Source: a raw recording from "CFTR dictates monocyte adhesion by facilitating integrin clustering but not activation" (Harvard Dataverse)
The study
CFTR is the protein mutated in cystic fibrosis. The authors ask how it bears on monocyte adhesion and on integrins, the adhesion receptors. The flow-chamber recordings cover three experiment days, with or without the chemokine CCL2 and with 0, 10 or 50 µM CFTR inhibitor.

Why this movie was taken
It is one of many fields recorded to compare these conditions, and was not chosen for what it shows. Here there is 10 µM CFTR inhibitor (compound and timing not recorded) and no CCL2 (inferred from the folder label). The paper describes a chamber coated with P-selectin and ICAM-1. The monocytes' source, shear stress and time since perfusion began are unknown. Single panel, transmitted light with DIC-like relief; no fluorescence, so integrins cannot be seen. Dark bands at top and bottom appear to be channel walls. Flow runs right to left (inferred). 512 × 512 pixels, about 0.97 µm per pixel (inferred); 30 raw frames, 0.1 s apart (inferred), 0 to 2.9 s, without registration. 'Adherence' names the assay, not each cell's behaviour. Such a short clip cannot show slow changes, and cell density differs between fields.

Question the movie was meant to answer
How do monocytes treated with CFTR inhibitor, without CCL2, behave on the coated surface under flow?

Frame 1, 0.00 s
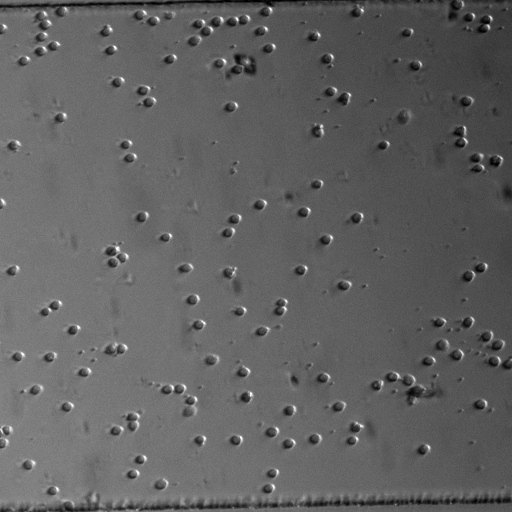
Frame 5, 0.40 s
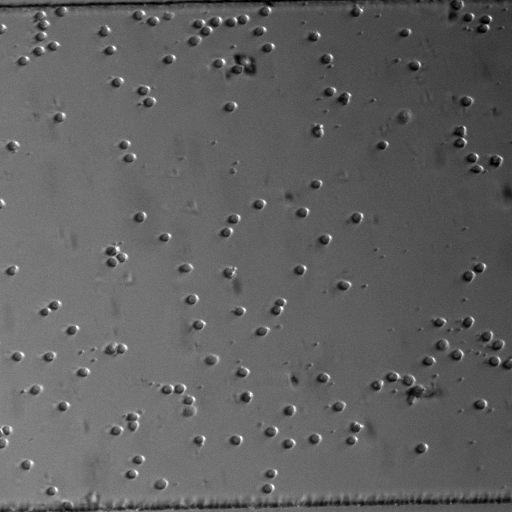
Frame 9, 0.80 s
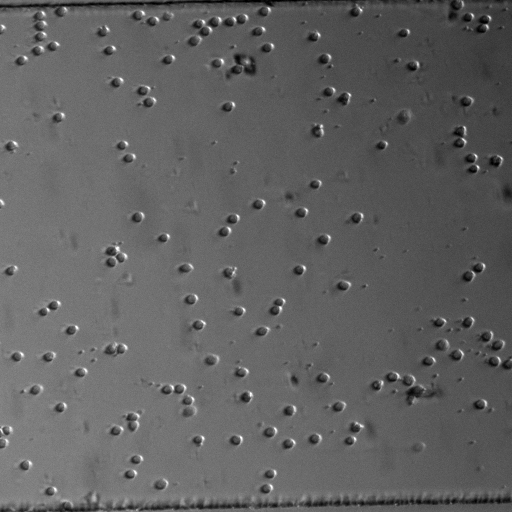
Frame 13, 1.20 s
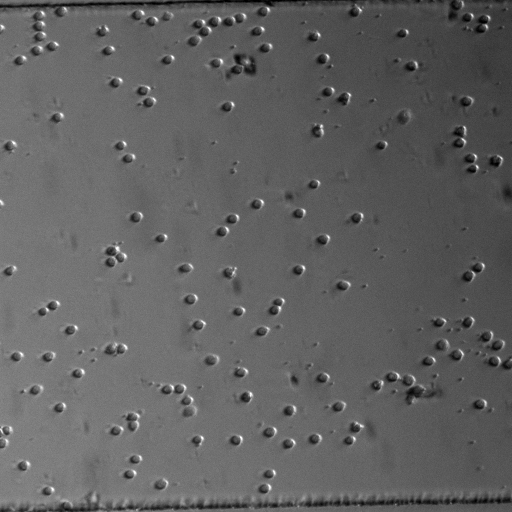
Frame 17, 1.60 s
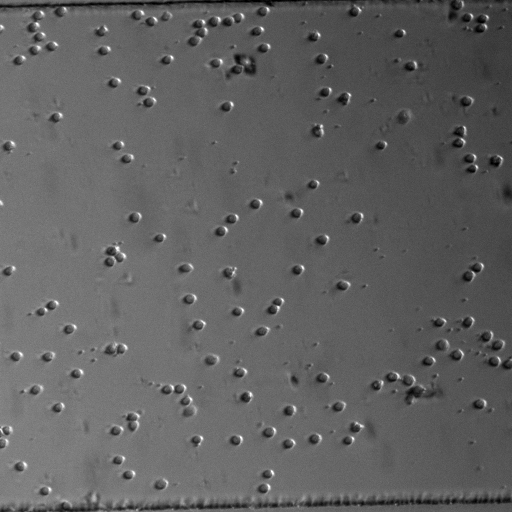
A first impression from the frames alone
Particle-bearing monocytes hold while clean neighbours roll. In the close-up, the five or so monocytes with small particles stuck to or beside them keep their positions for 2.9 s: both cells of a touching pair, the uppermost cell of a three-cell cluster and two single cells. By eye, nearly every clean round cell there moves about 5-14 µm. The clean exceptions are the fixed oval cell and a cell lodged against debris. Outside this region, two pairs with particles in the lower downstream quarter also hold. The association looks tighter here than the notes suggest, but not absolute, because one particle-bearing cell near the lower wall moved about 7 µm. Three inferences could explain it. If the particles are platelets, they could supply P-selectin or chemokine and activate integrins without added CCL2. Activated or dying cells could bind both debris and floor. Cells that have been still for longer could simply collect particles. If platelets drive holding, platelet contamination that differs between fields would confound the inhibitor comparison.

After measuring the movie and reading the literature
Monocytes touching particles usually stand still
In a flow chamber, 25 of 32 monocytes with small particles, bumps or a rough edge stood still while 61 of 82 smoother cells rolled, but no cell stopped or started during these 3-second clips, so whether particles cause the holding or just mark cells already stuck is untested.

Two things first. No cell in five movies stopped or started in the clip, so the order of events, and with it the cause, is untested. And automatic searches for spots outside the cell outline did not confirm the link in the main movie.

What is seen: monocytes here either stay within a pixel or roll several pixels downstream. I scored shuffled frame-1 crops for particles, bumps or roughness at the edge and then looked up movement. In the main movie 25 of 32 such cells held, against 21 of 82 others; in the close-up, 5 of 5. Position does not explain it (p=0.0002). The main movie was only partly blind. A second scoring, by me, of mirrored last-frame crops gave 24 of 29 against 22 of 82, kappa 0.66. Leaving out rough cells, 14 of 20 still held. The link repeats in three of the four other movies scored, one of them without inhibitor; the sparse fourth shows nothing. It is not absolute: over the five movies 16 such cells rolled and 103 others held.

Frames are raw and unaveraged, so processing did not create this. But one focal plane cannot separate a particle on a cell from one beside it, or from a protrusion, and about six of the 16 rollers merely left a floor particle behind.

What it means is inference. I favour particles as a mark of cells arrested earlier and spread or altered (55%). Flat-looking cells held 11 of 11, 7.9 expected. At least five rollers carried a particle onward. Eight of eight rollers kept moving past floor particles, although six slowed. Against this, body area does not absorb the link, and held cells were not clearly larger in the main movie. Platelet-driven holding (22%) and activated or dying cells (15%) remain open. A sticky floor (8%) gained support: particles nearby but not touching also went with holding, 21 of 34 against 16.0 expected, p=0.016.

The proposed confound finds little support: cells without particles held in 21/82, 14/93, 3/21 and 54/74 cases in four fields of one condition, so fields differ for other reasons. The full inhibitor comparison was not tested.

The record does not mention particles; the paper could not be read. The nearest paper opened, PMC6572270, shows platelet-bound leukocytes adhering more to endothelium under flow. What is left is a cell-by-cell association with unidentified particles. The decisive test is a platelet stain in longer recordings that catch cells stopping.

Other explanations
1. Platelets promote holding (about 22%). For: contact-range link without CCL2; particles look platelet-sized by eye; bound platelets raise leukocyte adhesion elsewhere (PMC6572270); 6 of 8 rollers slowed at floor particles. Against: 0 of 8 stopped; particle-carrying rollers. Identity untested. P-selectin is already on the floor by the paper's description, so platelets need add nothing there (inference).
2. Activated or dying cells bind debris and floor (about 15%). For: rough cells held 19 of 21. Against: without rough cells 51 of 65 still held, against 34.2±2.8 expected, p=0.0002. No viability dye.
3. Locally sticky floor (about 8%, raised after the added test). For: particles near but not touching also went with holding after stratifying by movie and position, 21 of 34 against 16.0±2.1, p=0.016; this partly contradicts contact-only action. Against: no clear enrichment in ring densities at 13-48 px, 7-10 around held cells and 5-7 around rollers per 10^4 px², not adjusted for movie.
4. Protrusions scored as particles: probably part of the effect; clear separate spots exist in the close-up.
Field confounding: among cells without particles, held fractions were 21/82, 14/93, 3/21 and 54/74 in four fields of the same condition, so particles do not explain field differences here. A contribution to the inhibitor comparison as a whole is untested.

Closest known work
Nearest: PMC6572270 (opened, passages): platelet-bound leukocytes from whole blood adhere to TNF-activated arterial endothelium in a flow chamber, and removing platelets with EDTA lowers adhesion. Same: particles on leukocytes go with adhesion under flow. Differs: stained platelets, endothelium, whole blood, counts of adherent cells. Left as new: only the cell-by-cell hold/roll association on this coated floor, with unidentified particles.
PMC3192052 (opened, passages): monocyte-platelet complexes raise monocyte adhesion via COX-2; static assay after 48 h.
PMC12867151 (opened, passages): neutrophils need platelets to hold on immune complexes under flow; other cell and surface.
PMC9692129 (opened, passages): P-selectin activates neutrophil beta-2 integrins, faster with ICAM-1, so holding without CCL2 may need no platelet.
PMC4126210 (opened, passages): review citing platelet RANTES deposition triggering monocyte arrest.
PMC13685610 (opened, passages): later work citing the CF monocyte result as its own; no adherent particles in the passages read.

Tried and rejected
Drift: rejected. Wall or downstream position: rejected by stratification, though holding rises towards the lower wall. Contact with a neighbour: rejected (30/71 against 73/128 among cells without particles). Data handling: the frames are raw, unaveraged and unregistered; frame-1 choice was tested by frame-30 rescoring. A single focal plane cannot tell a particle on a cell from one beside it: about six of the 16 particle-scored rollers only had a particle left behind on the floor (tiles 8, 135, 233, 287, 353, 442). The 2.9 s excerpt cannot have produced the association, but hides its order. Generic irregularity: dropped. Automatic any-spot ring: unreliable.

